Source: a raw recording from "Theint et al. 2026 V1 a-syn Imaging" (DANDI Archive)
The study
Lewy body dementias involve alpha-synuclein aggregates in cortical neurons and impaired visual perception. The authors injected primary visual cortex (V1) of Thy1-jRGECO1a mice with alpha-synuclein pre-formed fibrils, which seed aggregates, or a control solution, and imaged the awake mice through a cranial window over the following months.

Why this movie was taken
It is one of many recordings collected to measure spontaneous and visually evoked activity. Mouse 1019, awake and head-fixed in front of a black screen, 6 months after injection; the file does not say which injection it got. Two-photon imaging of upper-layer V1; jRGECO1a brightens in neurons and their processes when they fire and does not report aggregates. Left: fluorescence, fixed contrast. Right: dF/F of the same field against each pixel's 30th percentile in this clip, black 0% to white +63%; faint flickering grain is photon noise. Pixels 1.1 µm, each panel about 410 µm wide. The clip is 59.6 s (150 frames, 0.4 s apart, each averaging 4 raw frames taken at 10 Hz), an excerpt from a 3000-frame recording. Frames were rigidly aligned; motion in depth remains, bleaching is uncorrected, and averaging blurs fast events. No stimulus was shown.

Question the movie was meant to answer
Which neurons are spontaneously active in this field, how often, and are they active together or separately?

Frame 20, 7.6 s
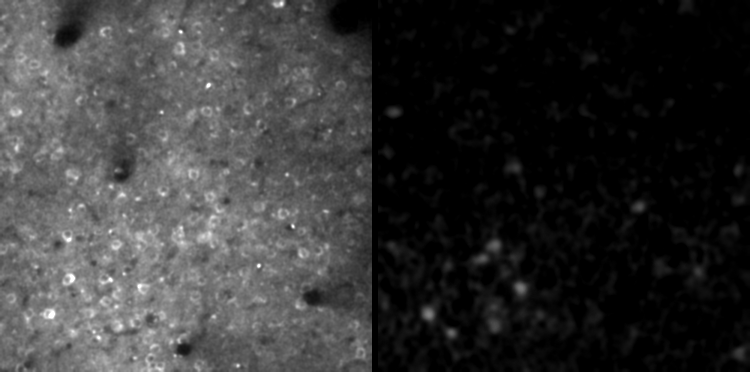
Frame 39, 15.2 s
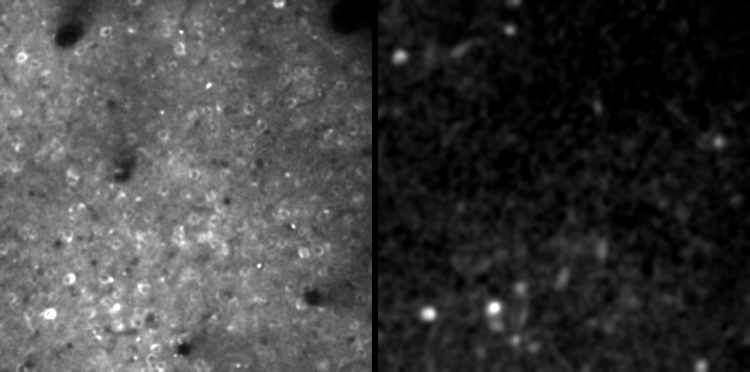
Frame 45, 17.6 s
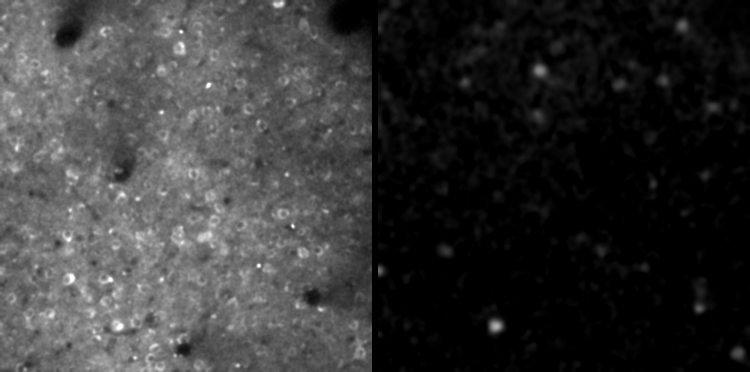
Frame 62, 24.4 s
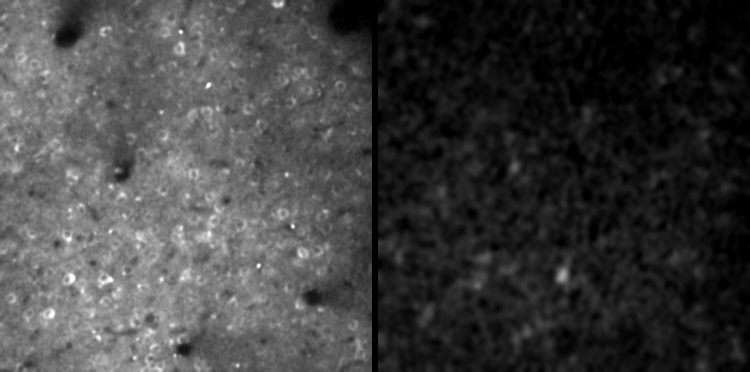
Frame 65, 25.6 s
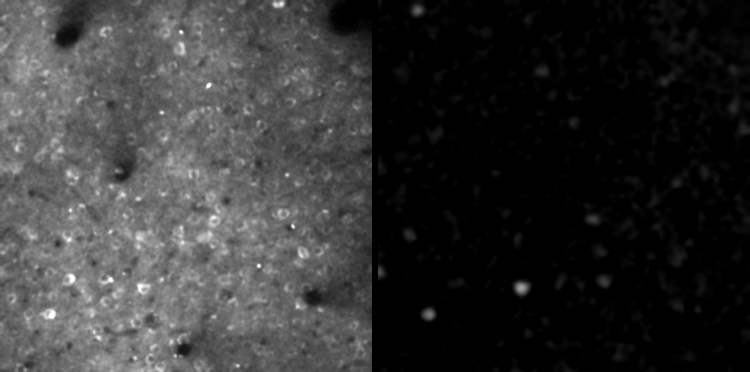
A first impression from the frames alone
One very recurrent neuron may switch partners between two co-active sets. The contact sheets show more structure than a loose local group. The mid-field partner is visible at 7.6, 8.4, 11.6, 13.6 and 25.2 to 25.6 s, each time with the hub raised too (weak at 11.6 s). The hub instead accompanies one or both of the close pair at 15.2, 27.2, 33.6, 50.8 and 52.4 s. The mid-field partner is absent or only weakly raised at those times and not clearly seen after 33.6 s, although the hub keeps firing. Established: in V1 one neuron can take part in several spontaneous ensembles. Inference: the hub may belong to two ensembles whose balance shifts during the minute. The cells were picked because they were active, and I compared only the sampled frames.

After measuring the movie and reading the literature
Busy neuron's companions overlap; no clean partner switching
A very active neuron in mouse visual cortex did tend to light up with neighbours, but in 5 of its 11 active bouts both supposed partner groups joined it, so the apparent clean switch between them came largely from looking at only some frames.

The decisive test, the full 3000-frame recording at 10 Hz, could not be run; what follows concerns four cells in one 60 s clip.

The first reader saw a busy neuron near a lower corner light up sometimes with a mid-field cell and sometimes with a close pair, and proposed that it switches between two sets of partners.

The cells are real and correctly placed, about 105 and 73 µm from the hub. The hub is on in 23% of frames; none of 131 cells exceeds it. It has 13 partners with correlation above 0.3, where shifted data give about 1. Most listed coincidences can be measured, though the hub is weak at 27.2 s and 11.6 s.

Clean separation does not hold. In frames missing from the contact sheets the mid-field cell is bright beside the pair, at 16.4 s and 32.8 s. It is also raised at 15.2 s, 33.6 s and 46.4 s. Of 11 hub bouts, 5 contain both sets, 2 the mid cell alone, 1 the pair alone and 3 neither. These counts move with threshold, and the bout-level association is not significant (p 0.20). In 34 hub-on frames both sets appear in 7, the mid cell alone in 9 and the pair alone in 7. Independence predicts 6.6 joint frames, so the partners neither avoid nor seek each other. Strict switching simulated over the same bouts gives a partial correlation near -0.54; the real value is +0.15. Partial switching is not excluded: if half the bouts were joint, +0.15 or more would occur in 39% of simulations.

Several results limit the positive side. After allowing for choosing among 130 cells, hub-mid survives (p 0.007) but the hub-pair and mid-pair links do not. Hub-mid correlation also falls from 0.61 to 0.14 after 34 s (p 0.059).

Could processing produce this? Averaging to 0.4 s and slow indicator decay can merge cells firing one after another, inflating overlap and hiding fast alternation. The 600-frame excerpt cannot show a slow trend reliably. Repeated frames and lateral motion are excluded, and the correlations persist without the worst plane-match frames; depth motion is not measured directly.

The best reading is a very active neuron whose companions join variably and about independently. Shared input, arousal and wiring are untested. Five other movies show no excess of exclusive partners, but the same cells could not be followed.

The source paper could not be opened. Overlapping spontaneous ensembles in V1 are published (PMC8376248), which leaves nothing established as new. Nothing here bears on alpha-synuclein.

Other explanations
1. Strictly exclusive ensembles. For: mid-only bouts at 24.4-26.8 and 29.2-30.0 s, pair-only at 50.4-52.8 s. Against: 5 of 11 bouts joint; partial r +0.15 where simulation gives -0.54; simulated values reached +0.15 in 0% of runs. Likelihood about 2%.

2. Partly separate, overlapping ensembles. For: hub-mid and upper-lower are the strongest links and the only ones to survive or nearly survive selection; 16 hub-on frames have one set, 7 both. Against: the joint count equals independence. If half the bouts are joint by design, +0.15 is quite ordinary (39%), so this cannot be excluded. Likelihood about 15%.

3. Change of partner balance through the minute. For: hub-mid r 0.61 to 0.14. Against: p 0.059, split chosen after the fact, 5% of the hub's pairings change as much, late joint event at 46.4 s. Likelihood about 6%.

4. Chance co-activity of busy cells for the hub-pair and mid-pair links. For: the selection-corrected p values. Against: the set-level comparison. Compatible with the main explanation; likelihood about 30% for the hub-pair link.

5. Neuropil, focus or repeated-frame artefact. For: the hub is mildly anticorrelated with the plane-match score (-0.28). Against: no duplicate frames, residual lateral shift 0.3 px or less, local neuropil subtracted, matrix unchanged in the 143 frames with good plane match. Likelihood about 5%. Depth motion was not measured directly.

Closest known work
PMC8376248 (Long-term stability of cortical ensembles, eLife 2021; passages opened) is the nearest paper opened. Same: two-photon imaging of awake mouse V1 spontaneous activity, co-active groups, neurons in more than one group. It reports about 50% of neurons in a single stable ensemble and under 20% shared. Different: layer 2/3 pyramidal cells followed over weeks with formal ensemble detection, no alpha-synuclein, and no minute-scale switching in the passages read. Left as new here: nothing established.

PMC8643497 (cortical circuit dysfunction in an alpha-synuclein seeding mouse, Brain Commun 2021; abstract opening only, a check, not opened). Same: in vivo cellular cortical activity in a seeded model. Different: striatal seeding.

PMC13060378 (network topology with hub analysis in mouse motor cortex; abstract opening only, a check, not opened). Same: hub analysis of two-photon data. Different: motor cortex, behavioural states.

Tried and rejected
- First trace extraction used the median absolute deviation as noise and found no hub events, because the hub is active so often; replaced by a frame-difference estimate.
- An overlap-count control for exclusivity was weak: synthetic exclusive overlap 0 against 3.9 expected, p only 0.059. Replaced by a simulated-switching control, which is strong for strict switching but weak for partial switching.
- My earlier wording of one co-active group at 85% was narrowed: the hub-pair and mid-pair links do not survive selection, and bout counts shift with threshold.
- Scan of the 10 busiest cells per movie for partners with r below -0.1: main 4 of 232 triples, others 11 of 1022, 4 of 630, 1 of 66, 0 of 47; the fifth had none. Partial r below -0.2 was more common: main 14 of 232, others 34, 19, 1 and 0. Triples share cells, so these are descriptive.
- Alignment to the other five movies failed: peaks 0.07-0.08.
- Lag: hub-mid, hub-upper and hub-lower all peak at zero lag, so no lead-follow order at 0.4 s.

